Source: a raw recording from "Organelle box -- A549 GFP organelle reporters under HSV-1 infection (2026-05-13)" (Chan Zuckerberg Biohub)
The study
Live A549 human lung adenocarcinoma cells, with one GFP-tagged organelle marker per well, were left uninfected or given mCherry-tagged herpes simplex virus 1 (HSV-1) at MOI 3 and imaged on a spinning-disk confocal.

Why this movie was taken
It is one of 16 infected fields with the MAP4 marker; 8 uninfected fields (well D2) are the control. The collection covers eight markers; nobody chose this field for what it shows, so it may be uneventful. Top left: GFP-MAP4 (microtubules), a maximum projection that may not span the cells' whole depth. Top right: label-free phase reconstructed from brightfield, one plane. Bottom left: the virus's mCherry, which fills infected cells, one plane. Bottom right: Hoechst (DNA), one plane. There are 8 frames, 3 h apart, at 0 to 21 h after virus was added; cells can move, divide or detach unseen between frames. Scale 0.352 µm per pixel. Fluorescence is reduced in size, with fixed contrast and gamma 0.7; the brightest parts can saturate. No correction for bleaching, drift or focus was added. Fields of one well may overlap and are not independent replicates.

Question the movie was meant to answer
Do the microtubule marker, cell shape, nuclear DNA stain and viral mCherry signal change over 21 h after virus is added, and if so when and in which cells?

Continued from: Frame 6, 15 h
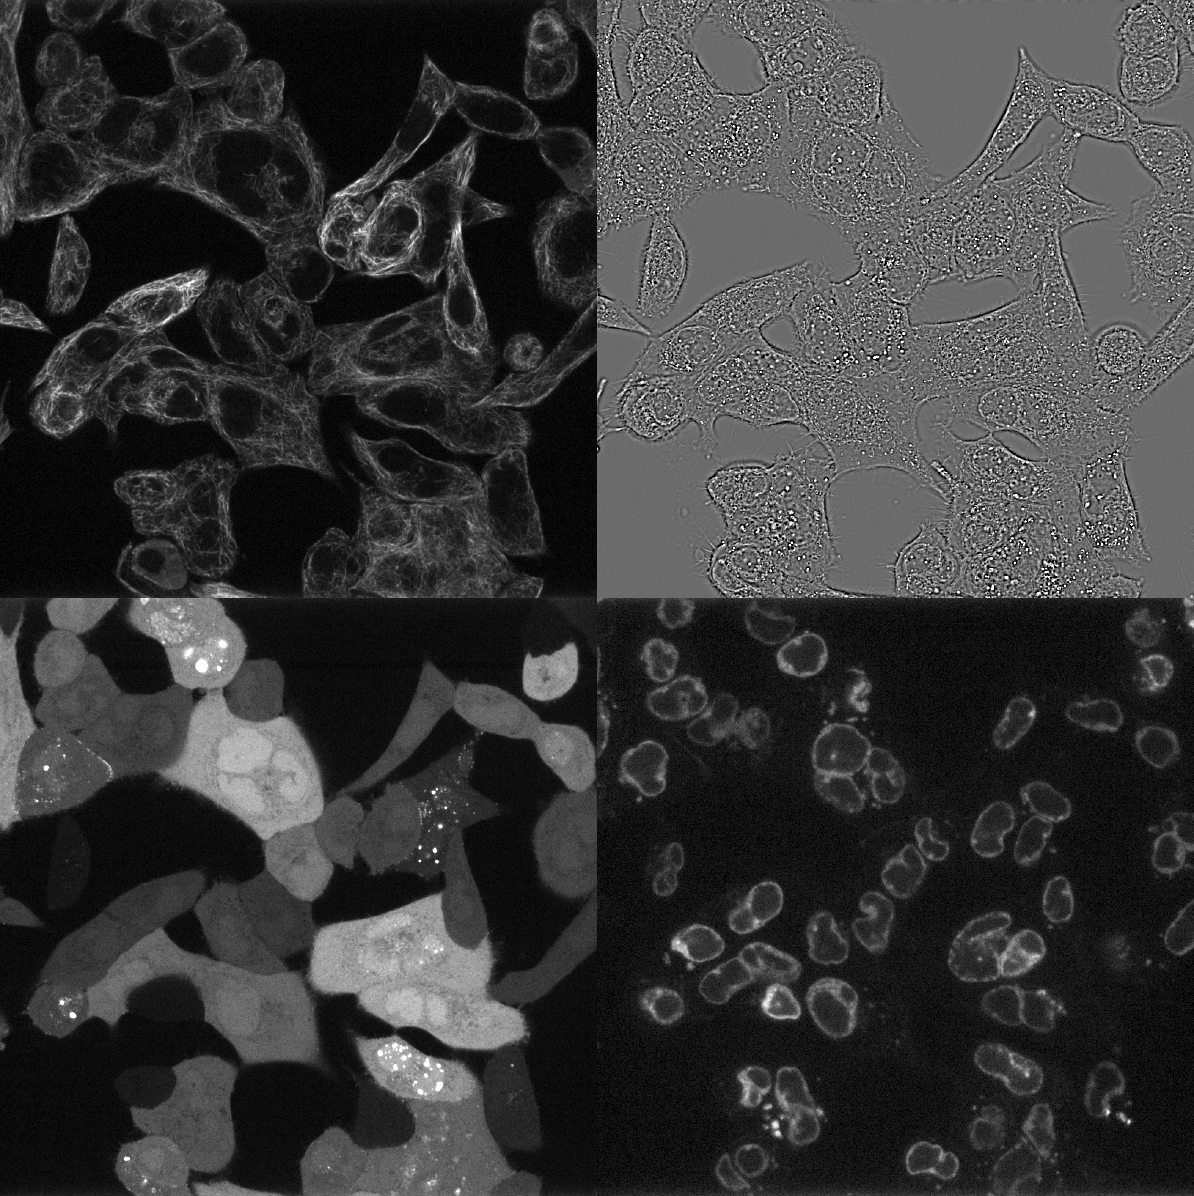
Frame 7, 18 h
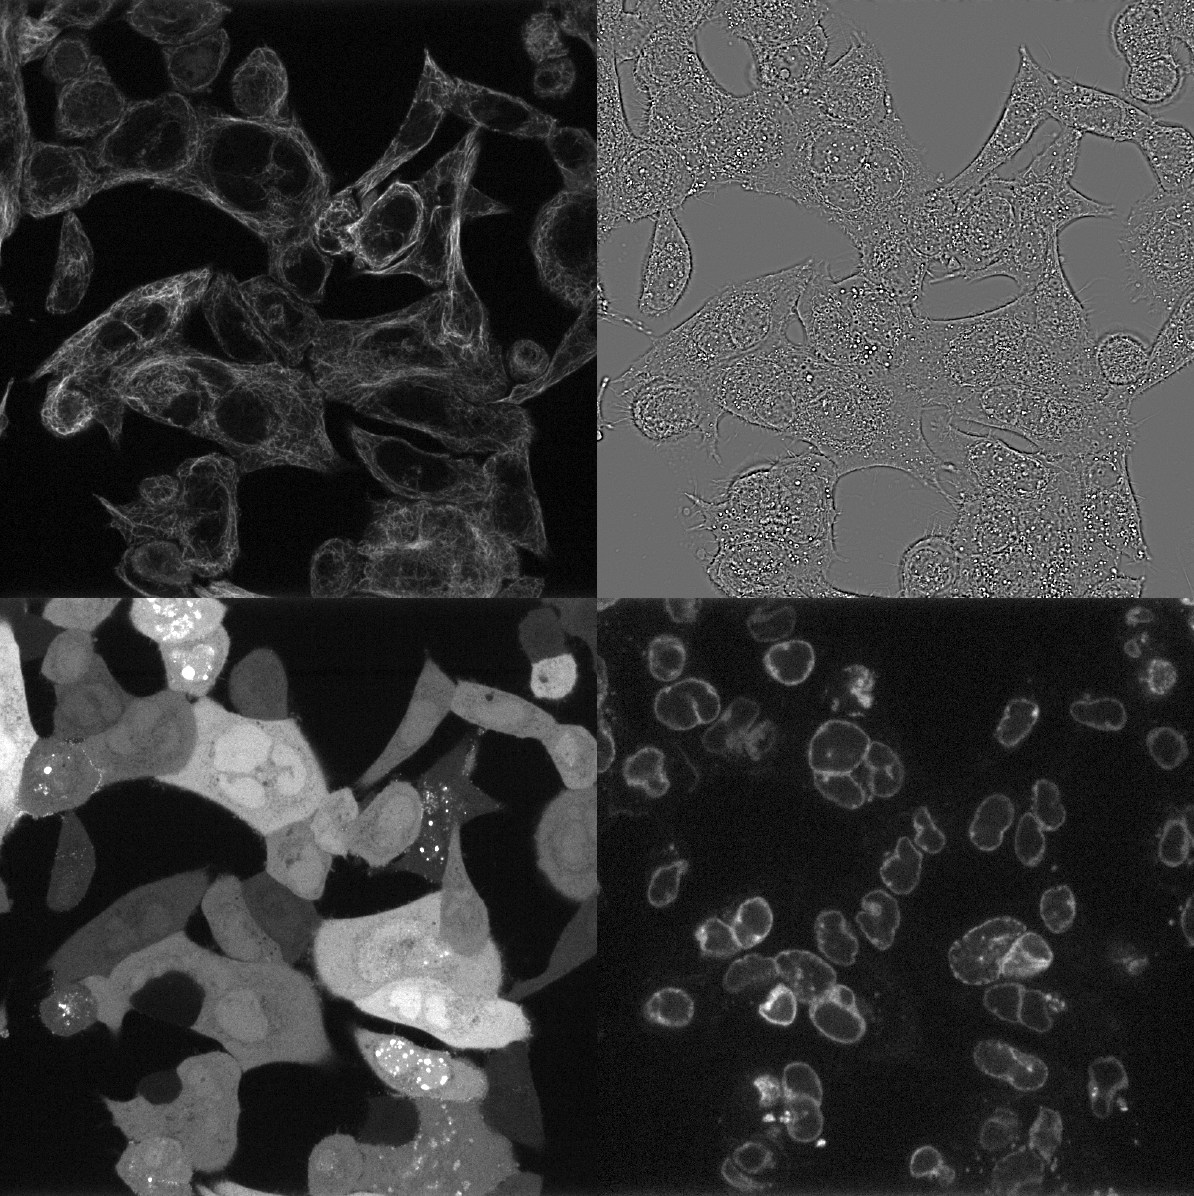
Late viral protein accumulation continues within cells that stay largely separate. The lower of the two central cells now clearly exceeds its upper neighbour across a sharp border, favouring independent accumulation over the fusion I considered at 15 h. The upper neighbour has stopped brightening, so expression is levelling off in some cells while others climb. Two compact cells beside the large upper-island cell and a cell at the far left also brighten markedly, fitting delayed or faster expression in individual cells.

The cell enclosed by a curved neighbour remains almost mCherry-negative despite a bright, hollowed Hoechst rim. At least two other cells, at the edge of the lower patch, are above background but have hardly brightened since 12 h, so their infection or reporter expression may have stalled.

MAP4 filaments still surround nuclei and fill the clefts between them in most cells, showing that extensive chromatin displacement can coexist with a microtubule network. In the top-edge pair with the brightest puncta, however, MAP4 has become partly diffuse, with a haze over the nucleus of the lower cell and fewer filaments, so loss of polymer or release of MAP4 is no longer confined to the lower-left island.

One of the two compact, MAP4-bright cells has contracted again into a knot of filaments, while most cells remain spread. In the upper-right pair, one cell's Hoechst appears as small separate bodies, possibly from nuclear fragmentation, though a focus change could contribute. Bright puncta persist, their identity unresolved.

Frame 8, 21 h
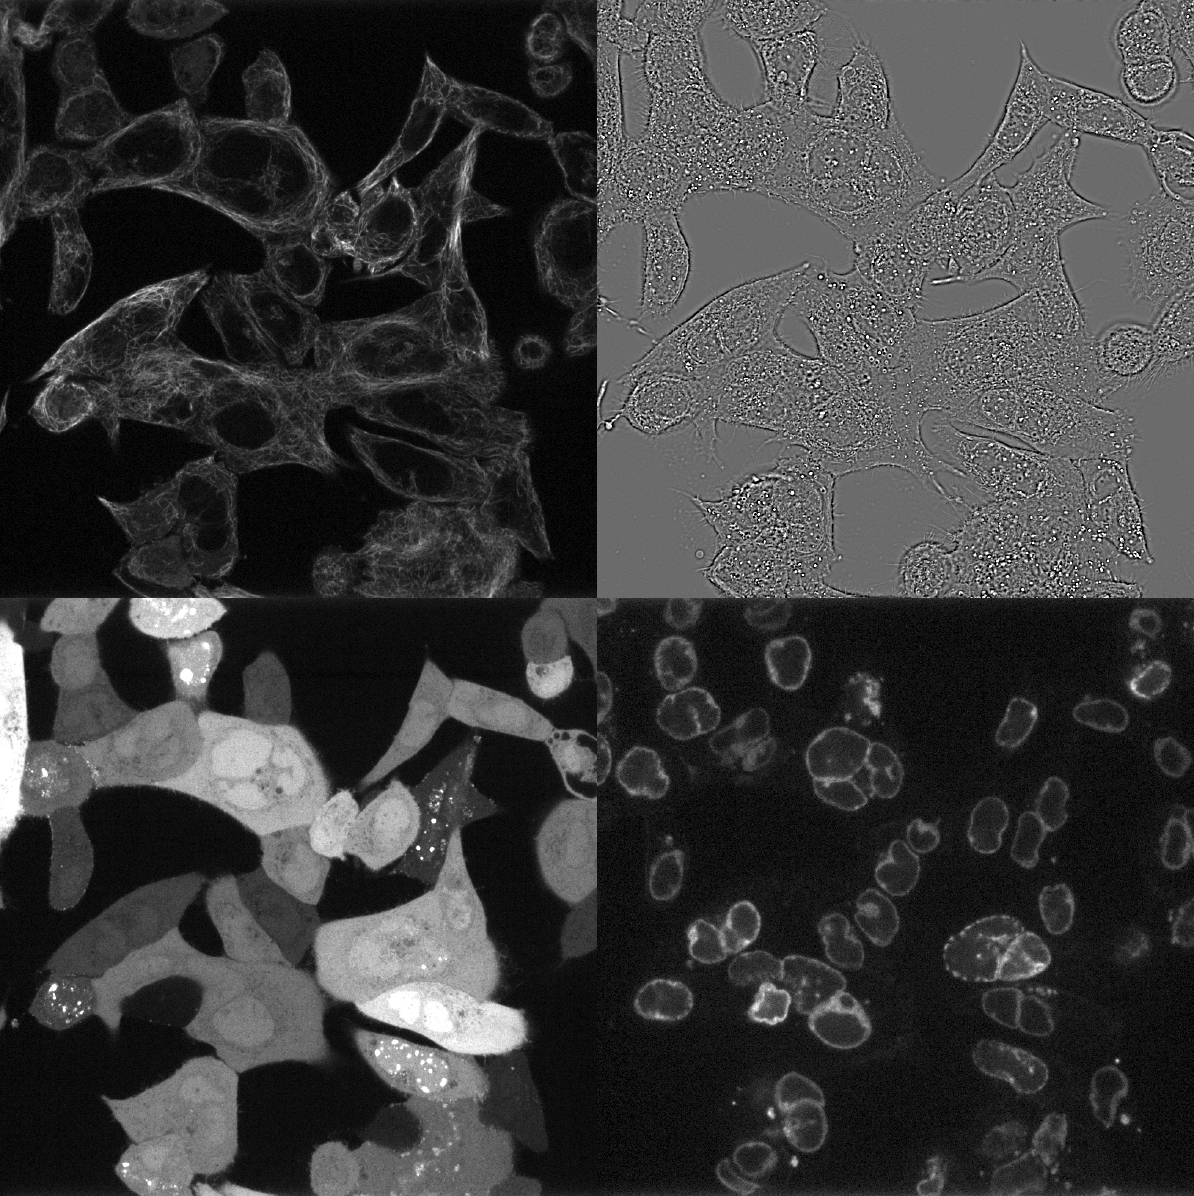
A late border disappears between two infected cells, but fusion is not established. At 18 h a narrow, dimmer cell lay against the upper of the two central cells across a sharp mCherry border. That step has now almost gone: the narrow cell has brightened to nearly its neighbour's level, and its separate nucleus remains. Its rise continues at about the pace of the previous 3 h, and the neighbour has not dimmed, so independent catch-up explains the change as well as cytoplasmic mixing does. Its cytoplasm also remains about a tenth dimmer. In other HSV-1 work, gB, gD and gH/gL drive cell fusion [PMC10144430]; no membrane marker tests it here. The lower central cell stays brighter and distinct.

A small, very dim cell in the lower-left island is no longer distinct, and its compact Hoechst-bright nucleus has gone too. Its larger neighbour kept brightening rather than being diluted, so death, detachment or displacement seems likelier than fusion. MAP4 is diffuse where it lay. The enclosed mCherry-poor cell remains sharply bounded.

A right-edge cell has developed clear vacuole-like spaces or blisters, suggesting late cytopathic damage. MAP4 remains hazy in the top-edge pair and parts of the lower-left island, yet most cells stay spread with filaments around Hoechst-rimmed nuclei, so microtubules persist to 21 h in most of the field. Uninfected cells by now approach confluence, still divide and keep textured nuclei, so the gaps and hollowed nuclei here are not normal ageing of the culture.

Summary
HSV-1 gives its genome to the nucleus, where transcription and replication proceed in compartments that displace host chromatin, while the cytoplasm makes viral protein. Microtubules can carry capsids, though no transport was tracked here. At 0–3 h the A549 cells had MAP4-decorated networks and textured nuclei, with only a trace of mCherry in one lower-island patch at 3 h. By 6 h a minority clearly expressed mCherry, some nuclei had Hoechst rims around dark interiors, and the islands had broken up. Expression reached most cells by 9–12 h, then rose at very different rates, probably reflecting unequal dose and onset. Hoechst rims became widespread by 9–12 h, and some nuclei were clearly swollen by 15 h, fitting replication compartments that were never labelled. Microtubules were mostly rearranged rather than lost, bending around nuclei and, from 12–15 h, filling clefts between nuclei of a large multinucleate cell; in a few cells MAP4 became diffuse from 15 h. Cells contracted, elongated and respread. Between 18 and 21 h the mCherry border between two cells almost disappeared, and another cell developed vacuole-like spaces.

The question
The movie and its uninfected controls largely answer it. mCherry is absent at 0 h, a trace in one patch at 3 h, clear in a few cells at 6 h, widespread by 9–12 h and still rising in many cells to 21 h, while some level off or stay very dim. Chromatin hollowing starts in some cells at 6 h and is widespread at 9–12 h, including in weak expressers; nuclei with a clearly dark core rise from about 10% to 56% between 6 and 9 h, with no such rise in two uninfected fields. Cells retract by 6 h, with or without detectable mCherry: MAP4-lit cover falls from 77% at 3 h to 55% at 9 h, while three uninfected fields keep spreading towards confluence and dividing. No mitosis is seen in this infected field. MAP4 signal per cell area falls by about 47% over 21 h against 6–16% in those controls, so bleaching alone does not explain the dimming. These differences go with the infected well, and two other infected fields agree, but there is one infected and one uninfected well, so well effects cannot be fully excluded.

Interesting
1. Between 18 and 21 h, a narrow cell nearly loses its mCherry border with the upper central cell. Fusion is possible, but the narrow cell rises at about its earlier pace and its neighbour does not dim, so independent accumulation fits as well. Confidence is high for the loss of contrast, low for fusion. Mixing differently labelled cells, with a membrane dye and faster imaging, would test it.

2. Some very dim cells, including the enclosed one, have hollowed nuclei. Infection may have stalled after replication began, or the reporter may lag or be poorly expressed. Confidence is high for the mismatch, low for the cause. Staining ICP4, ICP8 and a late protein, with EdC-labelled viral DNA, in the same cells would separate these.

3. From 6 h, bright mCherry puncta concentrate in certain cells, even where diffuse signal is weak, and multiply to 21 h. In a few of these cells, though not all, MAP4 turns diffuse from 15–18 h. The puncta could be lysosomal deposits, aggregates or assembly sites; the haze could be lost polymer or released MAP4. Confidence is high for the patterns, low for identity and any link. LAMP1, capsid and tubulin staining, with z-stacks, would identify them.

